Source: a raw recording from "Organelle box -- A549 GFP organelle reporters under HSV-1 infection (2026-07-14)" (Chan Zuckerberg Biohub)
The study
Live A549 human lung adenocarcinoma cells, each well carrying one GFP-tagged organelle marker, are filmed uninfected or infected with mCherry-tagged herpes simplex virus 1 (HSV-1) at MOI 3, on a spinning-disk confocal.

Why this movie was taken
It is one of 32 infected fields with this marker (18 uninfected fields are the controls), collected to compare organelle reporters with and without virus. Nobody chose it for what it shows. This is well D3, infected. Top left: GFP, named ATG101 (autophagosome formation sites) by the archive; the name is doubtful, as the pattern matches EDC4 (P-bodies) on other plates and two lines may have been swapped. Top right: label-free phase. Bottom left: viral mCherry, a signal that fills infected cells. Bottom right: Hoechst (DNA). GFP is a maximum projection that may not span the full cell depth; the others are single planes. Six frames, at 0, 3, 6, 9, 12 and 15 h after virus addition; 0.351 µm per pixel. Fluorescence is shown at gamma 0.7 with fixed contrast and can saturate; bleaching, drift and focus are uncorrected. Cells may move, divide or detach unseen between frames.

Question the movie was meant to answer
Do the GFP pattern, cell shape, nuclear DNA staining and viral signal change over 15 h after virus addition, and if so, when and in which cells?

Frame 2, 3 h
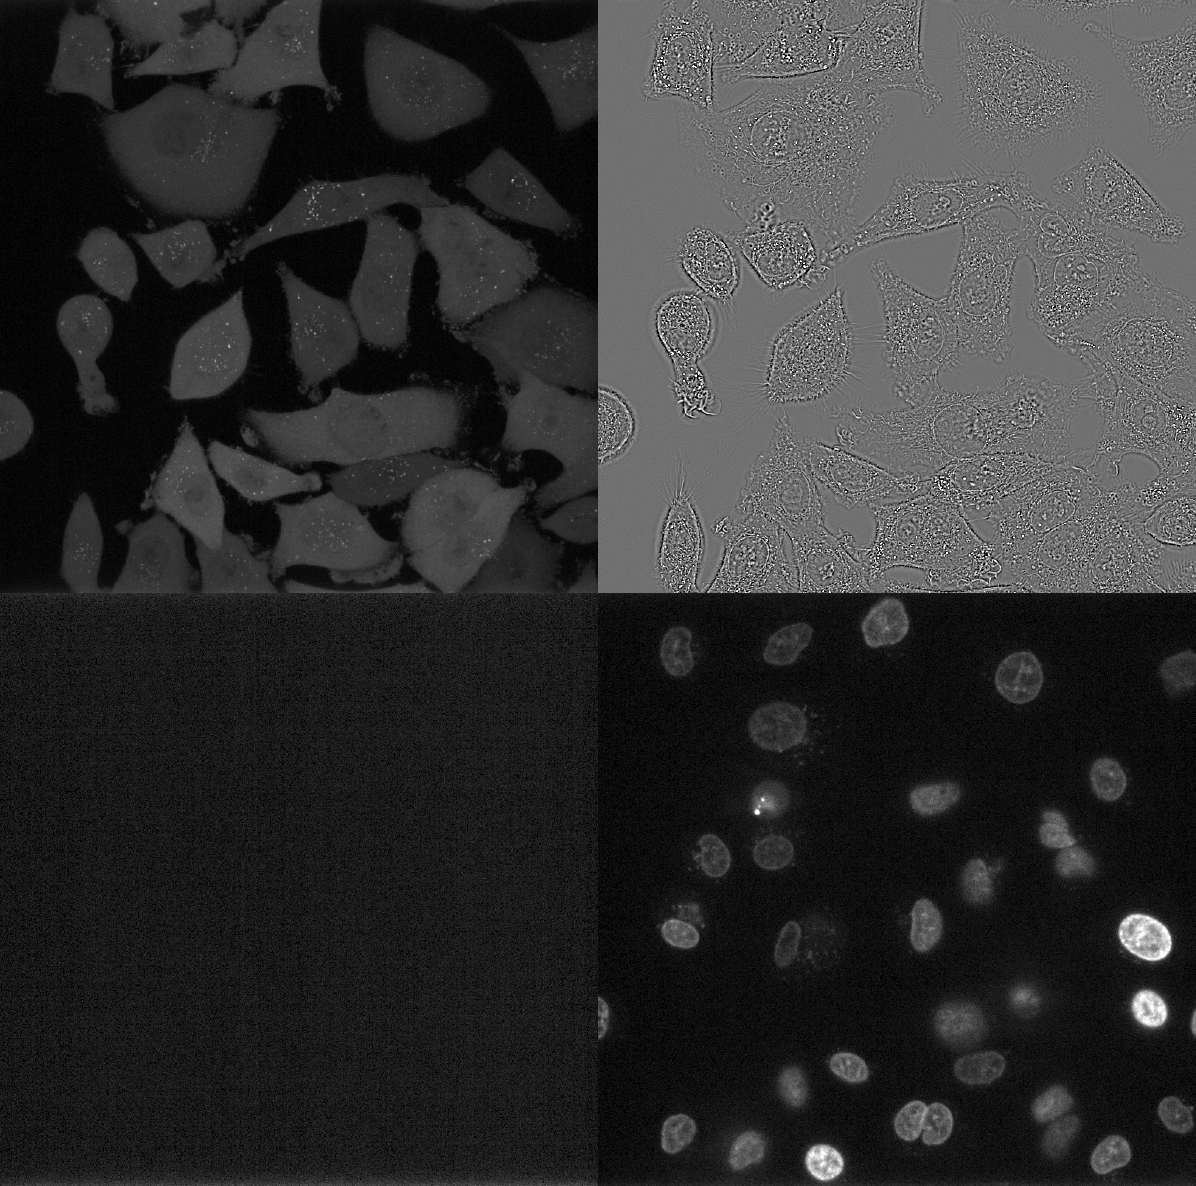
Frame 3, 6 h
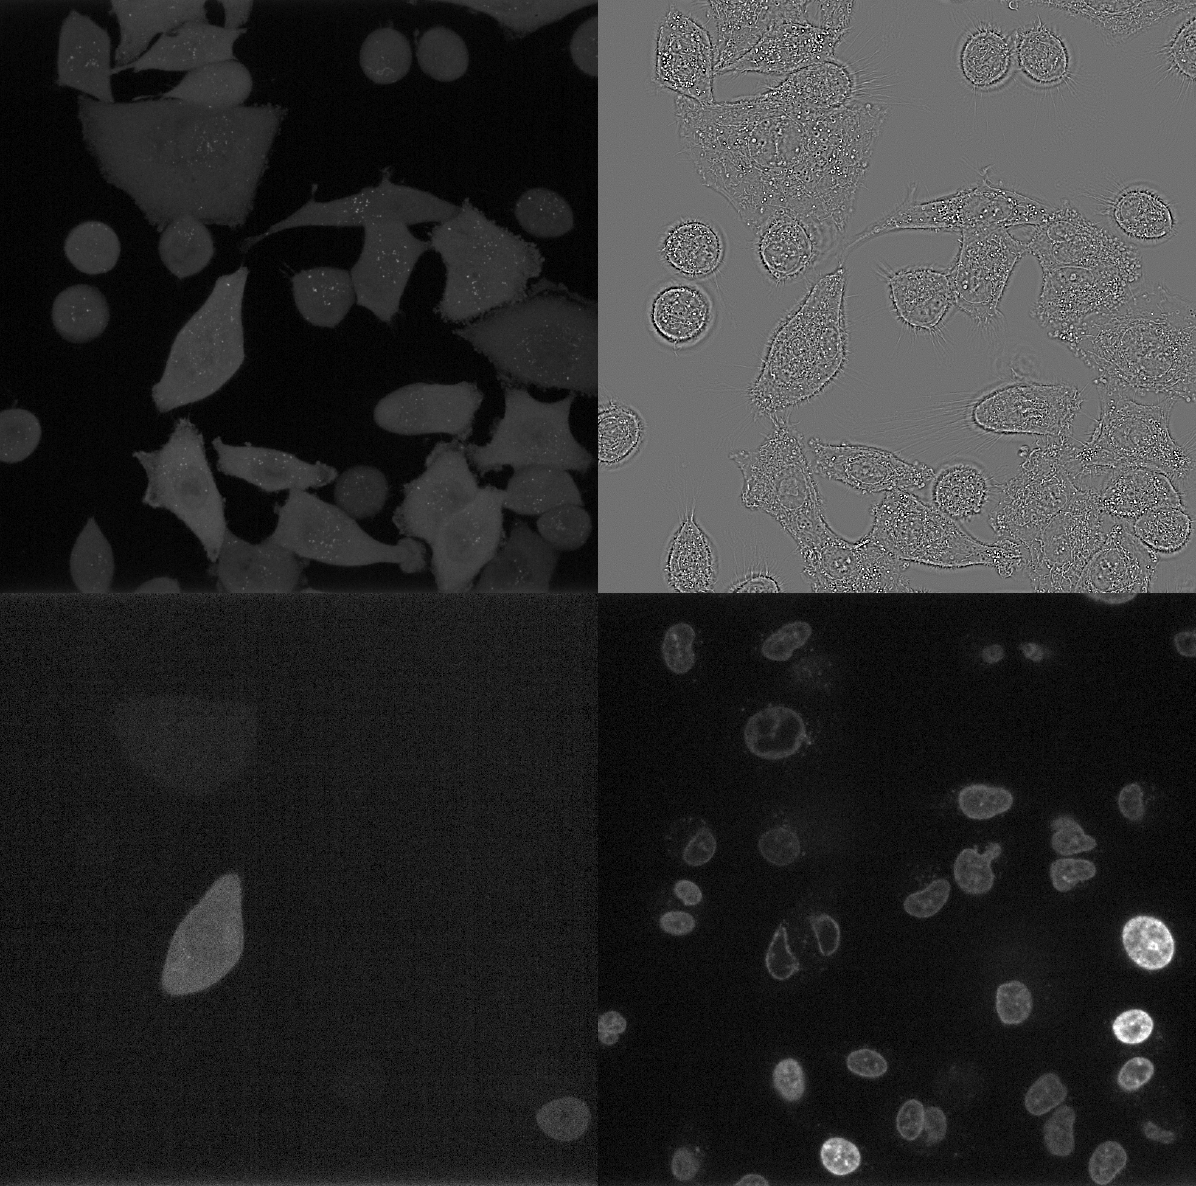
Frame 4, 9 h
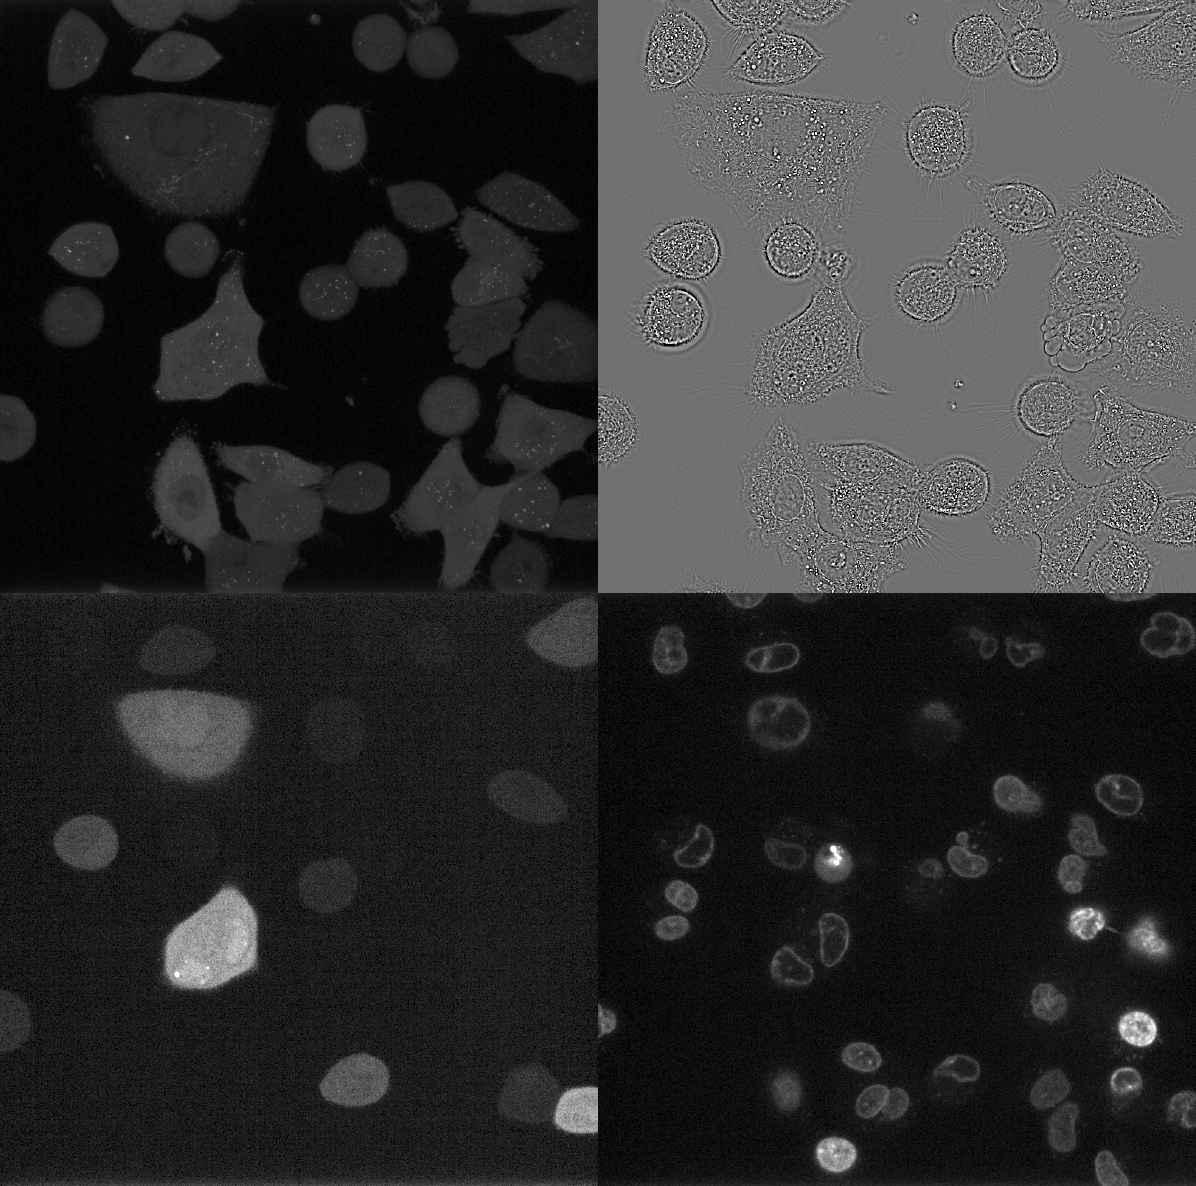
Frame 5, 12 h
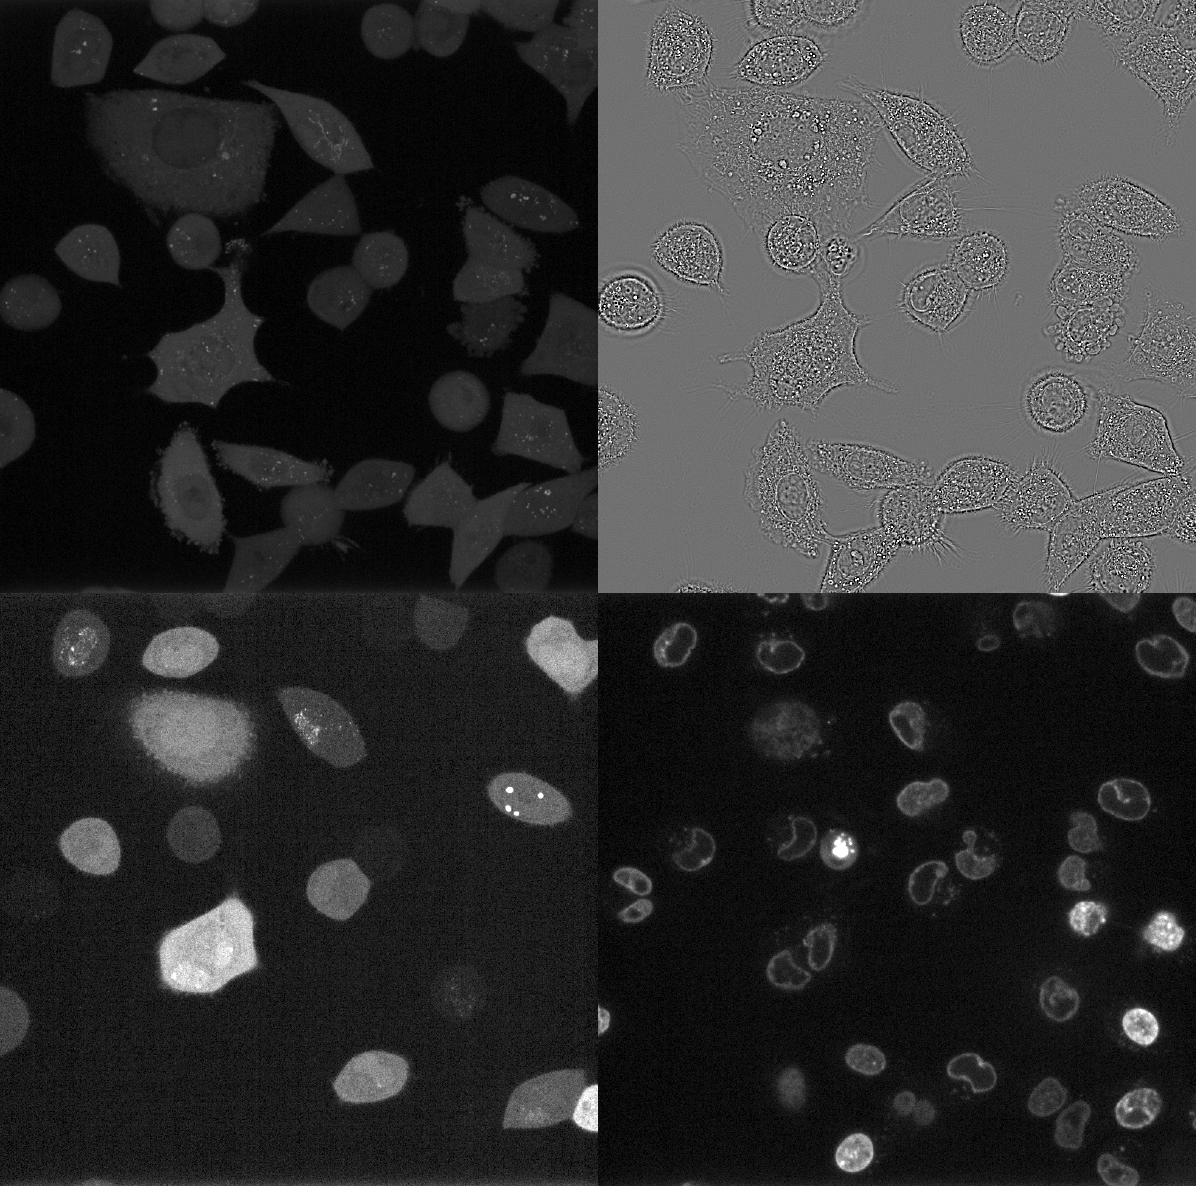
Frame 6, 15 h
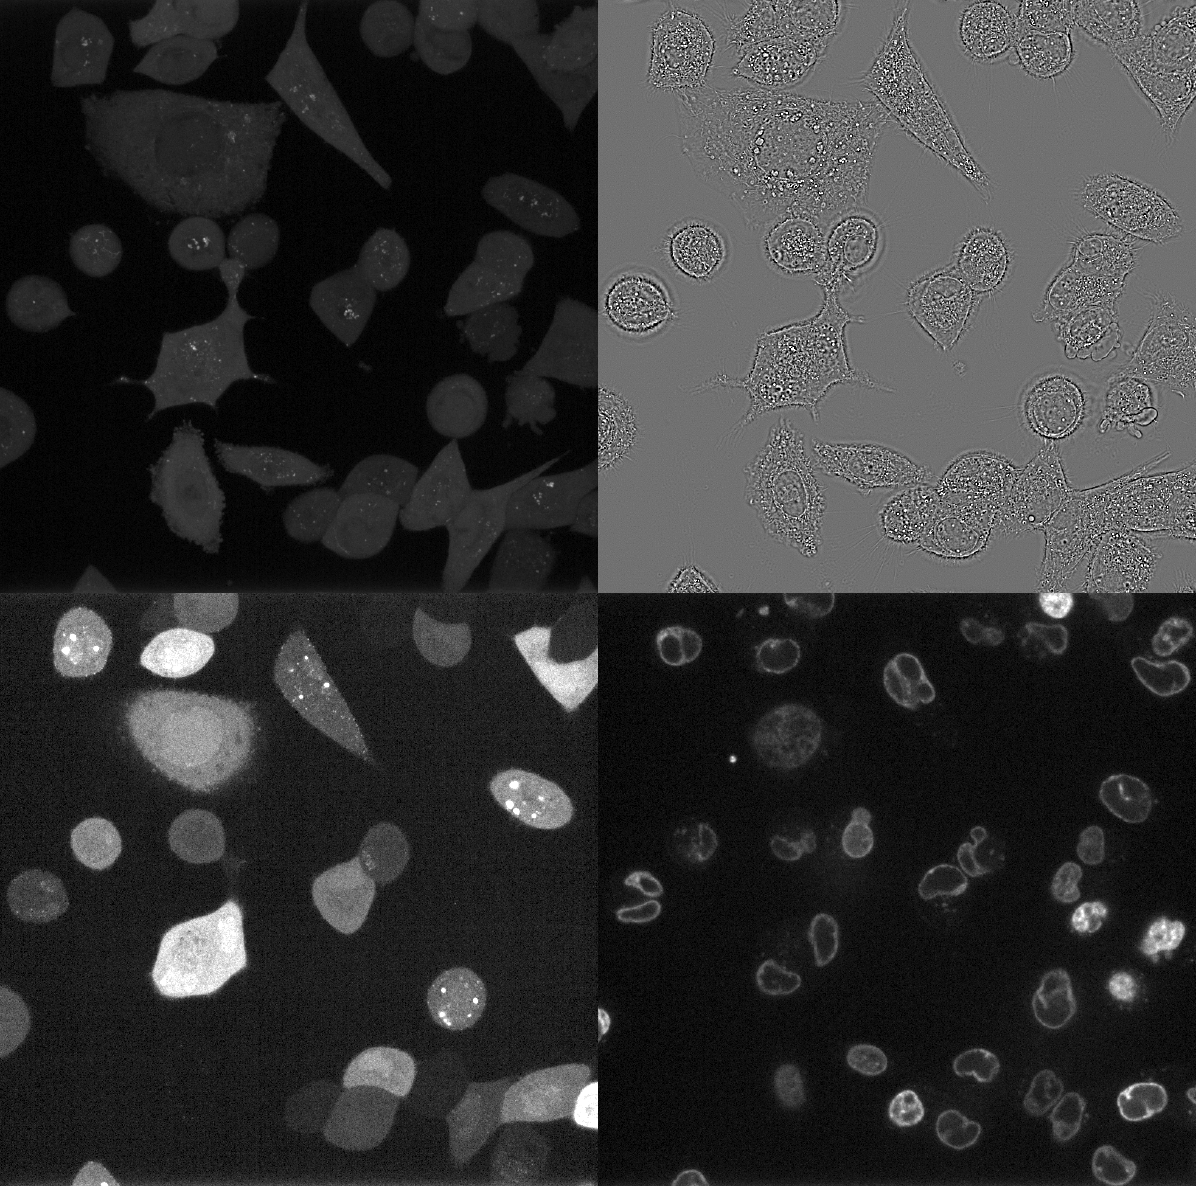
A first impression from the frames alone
Transient GFP threads and a branched network that resolve into puncta or blobs. Seen: the marker forms threads beside the nucleus in two infected cells at different times, then becomes scattered puncta or a few blobs. The threads do not match the mCherry foci. Established: neither P-bodies nor autophagosome formation sites are usually filamentous. Inference: infection may move the marker onto a cytoskeletal or membrane scaffold before compaction. The marker's identity is uncertain, and few cells show it.

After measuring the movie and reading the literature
Threads of a dot-forming protein in virus wells
In fields given herpes simplex virus 1, a GFP marker that normally sits in small dots formed threads or meshes inside about 19 cells across three of four fields. None were confirmed inside cells in the two uninfected fields opened, and what the threads are is untested.

First, what is missing. No scaffold label, marker sequence or mock-inoculum control exists here, only 2 of 18 control fields were opened, and there are two wells per condition. The observation can be confirmed; the proposed movement onto a scaffold cannot.

The marker is normally a scatter of dots. The first reader saw threads in two infected cells, and both are there: crossing threads beside the giant cell's nucleus at 9 h, and a branched network nearly 19 µm long in the spindle cell at 12 h. They do not follow the viral mCherry foci (correlation -0.02 and 0.19), although mCherry is one plane.

It is not confined to two cells. Scoring 722 ridge candidates in shuffled, unlabelled tiles gave definite threads in 20 of 190 late infected candidates and 2 of 105 late controls; before 9 h, 7 of 273 infected and 0 of 154 control. The two control hits were filopodia of one bright cell. Grouped by position, the infected hits are about 19 cells in three of four fields; C3_0 gave none blind and one by eye. The automatic length score alone did not separate the groups, and two uncertain hits at 3 h in controls show that early frames are ambiguous. I had also seen whole frames before scoring.

'Transient' holds partly. Of five followed cells, three lost their linked threads completely; two did not by the measure, although in the giant cell blobs inflate it. Spot brightness rose clearly in only two of five, the two the first reader named. A third D3_12 cell, judged by eye, kept small tangles beside blobs. At 3 h sampling, conversion of threads into blobs is inferred.

Visible mCherry is not required: at least three blind-scored thread cells have none above noise in the imaged plane, at 3, 6 and 15 h. Others clearly are infected, with bright mCherry and DNA at the nuclear rim. An early response, slow infection or an inoculum effect would all fit.

The projection could join stacked dots or folds into lines and may explain some hits, but not easily the branched networks well inside cells. A cytoskeletal or membrane scaffold is my leading guess; EDC4 self-assembly is the main alternative, since it oligomerises in vitro. The nearest virus paper opened reports loss of EDC4 puncta by a KSHV protein, not threads. My limited search found no match. Next: sequence the line, score all 50 fields blind, and film at short intervals with microtubule, vimentin and ER labels and mock inoculum.

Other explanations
Structure (alternatives):
1. Marker lies along an existing scaffold (microtubules, vimentin, ER or Golgi tubules), 45%. For: straight crossing lines, perinuclear meshes. Against: no label, no matching line noticed in phase.
2. EDC4 self-assembled into elongated P-body-like polymers, 30%. For: record doubts the name in favour of EDC4; EDC4 oligomerises in vitro. Against: no micrometre threads found in print; identity unverified.
3. ATG101 or another autophagy reporter on elongated membranes, 15%. For: archive name. Against: pattern resembles EDC4 on other plates by the record.
4. Folds, retraction fibres or projection, 10%. The maximum projection can merge stacked puncta or folds into lines, and resizing and gamma raise faint links. Against: continuous, branched lines well inside cells. Both control hits did fall here, so some infected hits may too.
Trigger (separate question):
5. Rounding, shrinkage or inoculum stress rather than viral gene expression, about 30%. For: mCherry-negative thread cells. Against: many rounded cells have none and spread cells have them. No mock inoculum is described.
6. Equally common in uninfected cells but missed, about 20%: only 2 of 18 control fields opened.
mCherry bleed-through, below 2%: mCherry-negative cells have threads.

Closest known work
Nearest opened: PMC8547432 (by keyword), KSHV kaposin B reduces EDC4 puncta through actin signalling. Same: herpesvirus gene, EDC4, cytoskeleton. Differs: puncta lost, no threads in passages read, latent-gene expression in endothelial cells. Left as new: micrometre threads of a puncta-type marker in HSV-1 wells.
PMC13103063 (by keyword): EDC4 C-terminal region forms coiled-coil tetramers, about 25 nm filamentous region, and higher oligomers, as purified protein; no virus.
PMC9987799 (by keyword): EDC4 in P-body assembly; no match for filament, tubular, elongated, fiber or thread.
PMC11083458 (by keyword): HSV-1 vhs and mRNA decay; no P-body morphology found.
Abstracts only: PMC9876383 (KSHV P-body disassembly by NDP52); PMC12475165 (Ebola VP35 binds EDC4); PMC8143212 and PMC11062386 (ATG13/ATG101); PMC5572415 (HSV-1 and Golgi integrity).

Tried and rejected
Object-length detector: borders and rows of puncta, no separation. Sato ridge detector: 1,375 candidates, mostly edges. Percentile-contrast detector: missed the giant cell's threads, so its counts mean nothing. Oriented filter: total length does not separate infected from control (A3_5 overlaps D3_4), so it only nominated tiles. Its first version gave no output. Colocalisation with mCherry foci not supported. A check crops were centred off the C3_6 mesh and give no test of it. The microtubule/vimentin search could not run.

